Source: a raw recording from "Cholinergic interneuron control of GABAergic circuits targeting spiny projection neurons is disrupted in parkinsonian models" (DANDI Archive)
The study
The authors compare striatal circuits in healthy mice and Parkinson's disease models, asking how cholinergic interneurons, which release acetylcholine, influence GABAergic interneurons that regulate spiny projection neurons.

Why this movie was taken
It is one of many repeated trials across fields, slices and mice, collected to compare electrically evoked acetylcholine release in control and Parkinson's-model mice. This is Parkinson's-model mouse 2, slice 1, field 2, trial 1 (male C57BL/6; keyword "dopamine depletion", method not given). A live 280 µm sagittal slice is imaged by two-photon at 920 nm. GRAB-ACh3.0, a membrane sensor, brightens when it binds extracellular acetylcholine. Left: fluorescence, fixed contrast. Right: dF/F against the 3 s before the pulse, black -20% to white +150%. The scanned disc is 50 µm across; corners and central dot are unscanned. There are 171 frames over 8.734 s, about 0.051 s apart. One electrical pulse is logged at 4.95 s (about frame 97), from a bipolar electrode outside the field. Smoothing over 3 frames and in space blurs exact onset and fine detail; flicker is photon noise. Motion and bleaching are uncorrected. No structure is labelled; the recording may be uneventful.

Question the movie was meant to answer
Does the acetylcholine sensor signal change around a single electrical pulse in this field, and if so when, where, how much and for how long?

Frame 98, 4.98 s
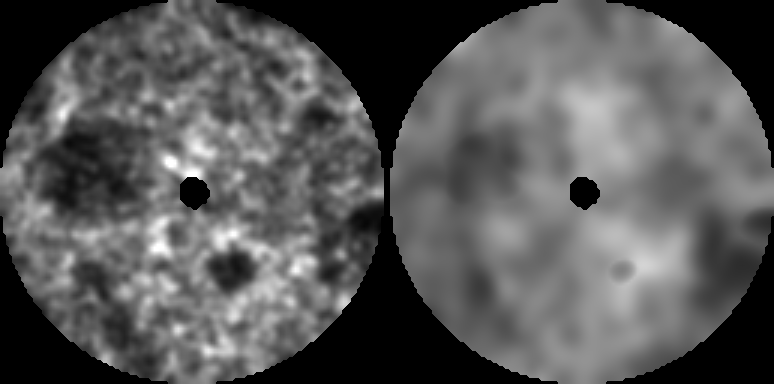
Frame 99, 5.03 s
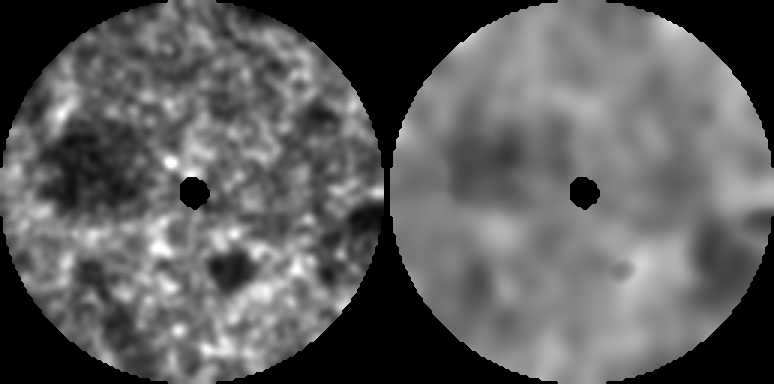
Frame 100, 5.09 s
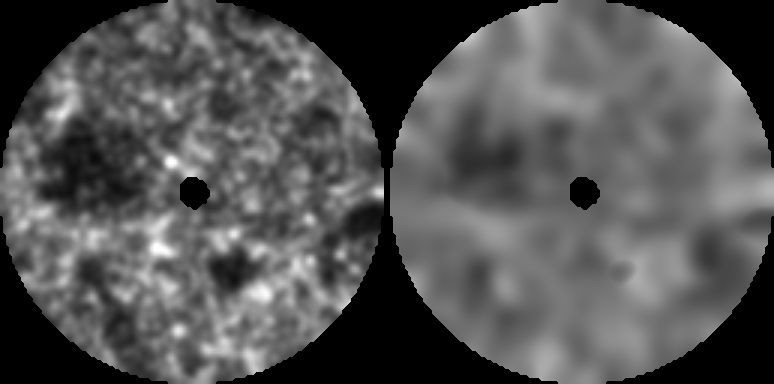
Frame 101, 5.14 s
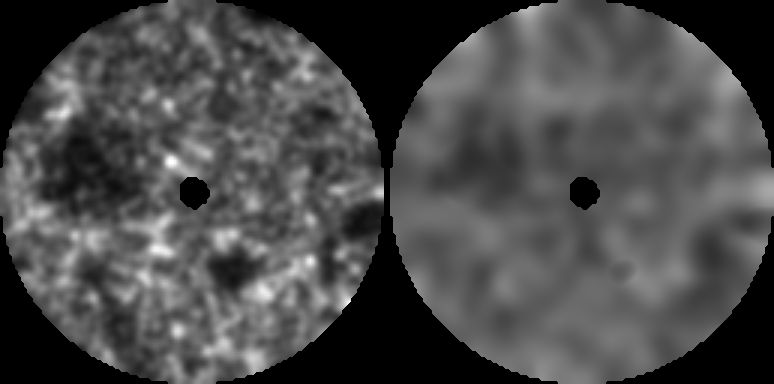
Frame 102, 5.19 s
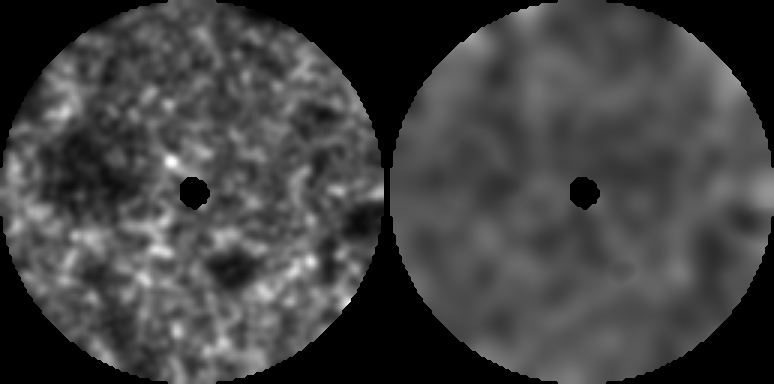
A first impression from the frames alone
The strongest response patch appears to decay faster than the field, so sensor unbinding may not set the common decay. The notes put this patch at about 110%, 80%, 50-55% and 35-40% dF/F at 5.03, 5.09, 5.14 and 5.19 s. The field average goes from 67% to about 35% over the same span. The patch therefore starts at about 1.6 times the field and ends almost equal to it. From 5.09 to 5.19 s these values imply a time constant of roughly 0.13-0.14 s, against about 0.21 s for the field. A scan-time lead would multiply the ratio by a constant during an exponential decay, so it cannot make the ratio shrink. If sensor unbinding alone limited the decay, every patch should fall at the same rate. A faster patch would put an upper limit on the sensor's own off-time and suggest that residual acetylcholine or local clearance slows the signal elsewhere. The different decays quoted for other fields from this mouse (0.25 and 0.37 s) point the same way. This goes against the single-dominant-step reading in notes 13 and 14. The main weakness is that the patch was chosen because it was bright, so regression to the mean could mimic fast decay.

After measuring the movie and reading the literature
Bright acetylcholine patch: faster fading not established
After one electrical pulse the brightest acetylcholine patch in this slice really is brighter than its surroundings and seems to fade faster for about 0.1 s, but patches picked for being bright often look like that by chance, and it then fades at the same rate as the rest.

The decisive test, a second trial of this field with the patch fixed beforehand, was not available, and no movie has an acetylcholinesterase inhibitor. What follows is one trial of one field, with five other movies for comparison.

A single pulse brightens the acetylcholine sensor across the field, and the neuropil beside the small dark gap brightens most: 104% dF/F at frame 98, about 1.5 times the field at frame 99. The first reader said this patch also fades faster, with tau 0.13-0.14 s, so that sensor unbinding cannot set the decay.

There is an early difference to account for. Over frames 99-102 the crescent has tau 0.176 s against 0.239 s for tissue at the same radius. The spiral scan samples the rim late, but that does not explain it: the ratio falls as much at equal radius. An annulus set by the gap, not by brightness, gives p 0.025 and 0.042, uncorrected.

The difference does not last, and looking for a bright patch makes one. From frame 101 the order reverses, 0.224 v 0.189 s, with overlapping intervals. When the search for the brightest disc is repeated in simulations with one shared time course, early drops this large occur in 7-10% of runs and tau ratios this low in 14-17%. None of 6 movies has a brightest disc that beats this null. Sixty tiles scatter no more than noise (chi2/df 1.08), and tiles ranked at frame 98 and fitted from 101 give 0.220 s bright and 0.209 s dim. Power is limited: an injected 0.135 s patch is caught in 60-75% of runs, a 0.18 s patch in 24-39%. I put a real brief fast phase at 25%. The three-frame averaging and spatial smoothing share noise between neighbouring frames and so help selection mimic fast decay; the excerpted single trial gives no check.

The wider idea has some support elsewhere. Three fields of this mouse decay at 0.215, 0.245 and 0.375 s, and in the slowest, bright tiles are faster than dim ones (0.338 v 0.458 s, ratio CI 0.65-0.85), clearly in 1 of 5 other movies and weakly in 1 more. The bright-minus-dim part there decays at 0.20 s. A slower spread-out signal on a shared step would fit; whether it is lingering acetylcholine is untested.

The source paper compares amplitudes and calls kinetics similar; I found no regional decay in the passages read. The nearest result opened, PMC13449880, already lengthens this sensor's striatal decay by blocking acetylcholinesterase. What is left is a modest field-to-field lead.

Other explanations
(1) A real brief fast phase (about 100 ms) at a release-rich patch, by local diffusion or clearance: about 25%. For: annulus p 0.025-0.042; crescent tau 0.176 v 0.239 s over 99-102. Against: search-matched p 0.07-0.17 in the early windows, reversal from frame 101, no tile heterogeneity.
(2) Patch faster throughout the decay, as first written (0.13-0.14 s): below 5%. Against: 101-112 ratio 1.09-1.12.
(3) Scan-order lag of the rim: real (outer ring 19% at frame 98, peak at 100) but does not explain the drop, because the ratio to same-radius tissue falls as much.
(4) Sensor unbinding sets every decay in all fields: about 15% as a general claim. Against: three fields of this mouse give 0.215 (0.202-0.220), 0.245 (0.230-0.258) and 0.375 s (0.352-0.393). One trial each, so an additive slow signal in s3f1, lingering acetylcholine and slower clearance are not separated.
(5) Motion, clipping, repeated frames: below 3%. Sensor saturation would slow bright patches (established reasoning), the opposite sign.

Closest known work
Nearest: PMC13449880 (opened, passages): GRAB-ACh3.0 in mouse striatal slice, single pulses; one-phase decay half-life is lengthened by an acetylcholinesterase inhibitor. Same sensor, tissue and stimulus type, and it already shows clearance can shape the decay. Differs: no within-field or field-to-field map. Left as new: only the field-to-field difference, on one trial per field.
PMC7255799 (opened, passages): iGluSnFR signals outlast unbinding, and fractional decline is fastest near release. Same logic, glutamate.
PMC8878708 (opened, passages): model of short-range, diffusion-dominated striatal ACh, with AChE mattering away from release sites.
PMC7850973 (opened, passages): tabulates GRAB-ACh3.0 tau-off near 900 ms; all fields here decay faster than that.
PMC13214266 (opened, passages): spatially restricted release, spread near or below 1 um; no GRAB-ACh decay map.

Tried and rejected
My own first reading that the late rim explains the drop (rejected: equal-radius ratio falls 1.58 to 1.25). Tile tau v peak amplitude sharing raw frames (negative in 5 of 6 movies, zero in the control; absent here with independent frames). Using the later rise of the ratio (1.29 to 1.86 at frames 103-106) as evidence: too noisy at low signal. Rotated discs at the same radius (0.18-0.25 s; patch disc 0.208). A second bright patch at the top: 0.170 s over 99-102, 0.225 over 100-104, 0.176 (0.137-0.210) over 101-112, inconsistent, its last window on the fast side. Drift windows post-130 v post-150: no change.

